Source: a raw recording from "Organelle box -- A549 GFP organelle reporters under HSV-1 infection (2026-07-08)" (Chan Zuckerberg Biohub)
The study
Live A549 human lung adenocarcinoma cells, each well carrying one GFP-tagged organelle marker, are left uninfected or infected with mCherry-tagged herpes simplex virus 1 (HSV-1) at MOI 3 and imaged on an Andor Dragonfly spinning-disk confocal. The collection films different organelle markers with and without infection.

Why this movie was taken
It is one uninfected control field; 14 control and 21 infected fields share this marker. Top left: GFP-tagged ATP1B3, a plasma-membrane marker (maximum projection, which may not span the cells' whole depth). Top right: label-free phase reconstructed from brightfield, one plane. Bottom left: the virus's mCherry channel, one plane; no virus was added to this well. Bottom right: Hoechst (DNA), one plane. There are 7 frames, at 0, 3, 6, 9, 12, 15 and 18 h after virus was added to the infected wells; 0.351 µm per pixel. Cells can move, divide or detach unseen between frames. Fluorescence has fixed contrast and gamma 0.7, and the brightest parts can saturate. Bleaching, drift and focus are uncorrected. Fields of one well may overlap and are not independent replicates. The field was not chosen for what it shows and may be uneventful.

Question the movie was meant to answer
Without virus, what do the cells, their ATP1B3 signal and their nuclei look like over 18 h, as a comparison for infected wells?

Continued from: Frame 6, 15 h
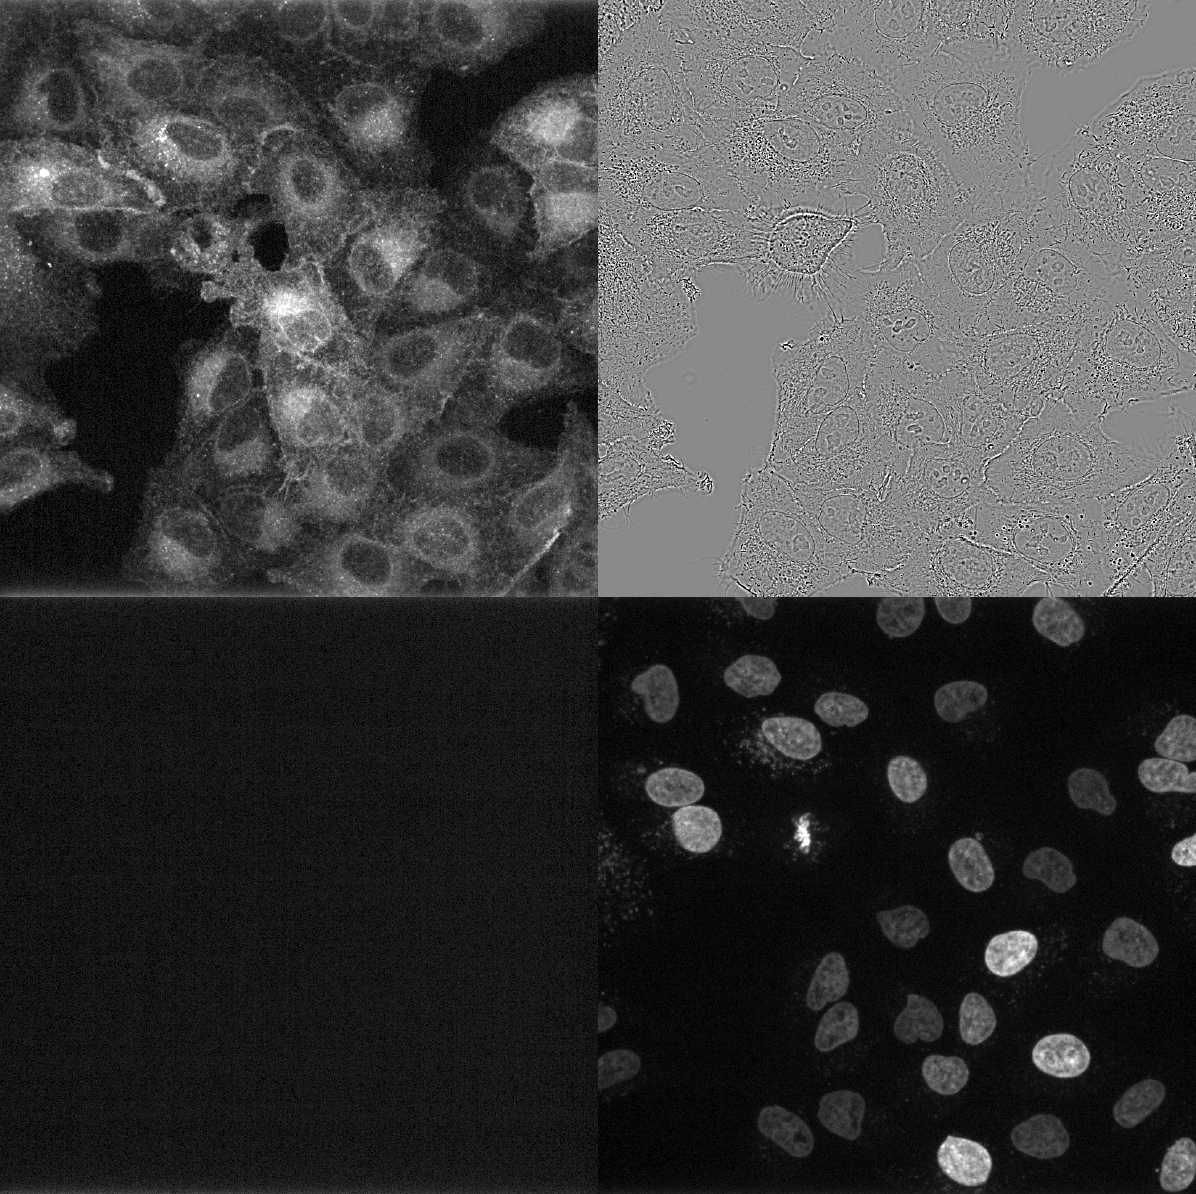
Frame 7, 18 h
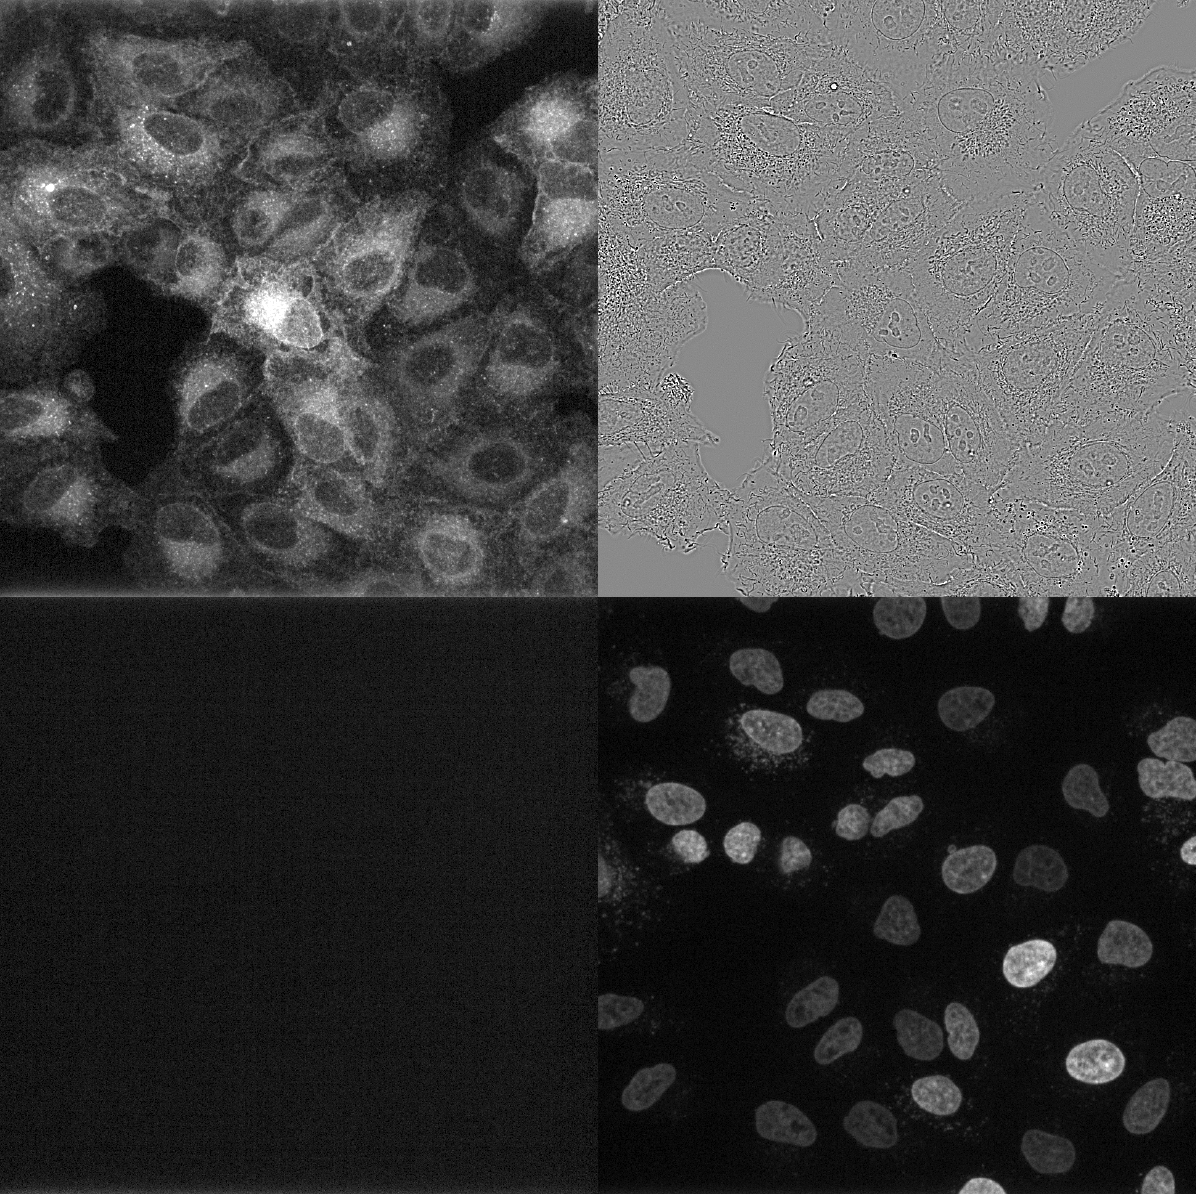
The uninfected cells are still dividing and are sealing the gaps around the places where they divide. The metaphase cell has left mitosis: its plate, rounded body and retraction fibres are gone. Around its site, seven interphase nuclei replace three nuclei and the plate, so two neighbours probably divided unseen too, although the sister pairs cannot be assigned. The small, compact, fairly bright nuclei suggest recent exit from mitosis. At the upper right, two smaller nuclei replace one, another probable division. The small holes beside the mitotic cell have closed as daughters or neighbours re-spread.

At the left edge, the lower process has broadened into a lamella that reaches the central island, and its nucleus advanced about 13 µm, supporting migration whatever its lineage. The presumed central daughters have smoother nuclei, consistent with G1 recovery. The upper one's juxtanuclear ATP1B3 is brighter, probably from secretory-pathway accumulation, though cell thickness could contribute. mCherry is empty, so crowding, division and nuclear irregularity here need no virus.

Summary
Uninfected A549 cells form adherent islands that spread, exchange neighbours and divide, while ATP1B3, the Na⁺/K⁺-ATPase β3 subunit, marks their surface and internal membranes. From other work, only assembled α–β pairs leave the ER for the plasma membrane (PMC8192048).

Between 0 and 3 h, cells crawled and turned over ruffles. By 6 h the upper cell was in metaphase, rounded on retraction fibres, and by 9 h its daughters had flattened. At 12 h one cell was in prophase or prometaphase and another in late anaphase or telophase; both had divided and re-spread by 15 h, when a neighbour reached metaphase. It had left mitosis by 18 h. Other divisions are inferred from paired smaller nuclei.

Visible nuclei rose from about 26 to 41, counting partial ones, through division and some migration into view. Cell cover rose from roughly two-thirds to nine-tenths of the field and the islands merged, leaving a few gaps. Adhesion loss and recovery accompanied mitosis; Cdk1 and actin control is known from elsewhere.

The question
The movie answers this clearly for this field, but only partly for the control population. Without virus, cells remained attached, motile and proliferative for 18 h, with no visible widespread rounding or lysis. ATP1B3 marked contacts, ruffles, juxtanuclear membranes and puncta, varying widely between cells; it dimmed overall and contact lines were weaker by 18 h. Interphase nuclei were oval, lobed or indented, usually with nucleoli. Rounding and condensed chromatin at 6, 12 and 15 h belonged to mitosis, as 9, 15 and 18 h confirm. mCherry showed no infection-like signal, only one faint intracellular body until 12 h; in an infected field, mCherry fills whole cells by 12 h. Two other control fields also crowded without mCherry. Three-hour sampling and uncorrected bleaching or focus limit rates and intensities.

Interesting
1. One strongly expressing cell carries a small persistent Hoechst-positive body beside its nucleus, coinciding with bright ATP1B3 at 3–18 h. A very faint mCherry signal matches it from 0 to 12 h, weakens, and is undetectable at 15 and 18 h. Signal in all three channels, fading in one, suggests an autofluorescent lysosome or engulfed debris; a micronucleus is less likely but not excluded. Colocalisation is fairly certain, identity is not. Test with spectral imaging, lamin and LAMP1 staining.

2. Three Hoechst-bright nuclei apparently persist undivided, while several dimmer cells divide. They may be arrested, hold more DNA, or stay bright through low dye efflux. Confidence is moderate, because tracking has 3 h gaps. Test with FUCCI, EdU, γH2AX and ABCG2 inhibition, comparing unstained cells for Hoechst or light toxicity.

3. ATP1B3 dims without a general inward shift as cells crowd. Typical juxtanuclear signal stayed about 2.1–2.2 times the peripheral signal from 3 to 18 h, after 2.5 at 0 h, although single cells such as one central daughter brightened there. Two other control fields also dimmed. Bleaching, dilution by division and contact rearrangement are all possible. The dimming is fairly certain, its cause is not. Test with imaging at fewer time points, surface biotinylation and z-stacks at controlled density.

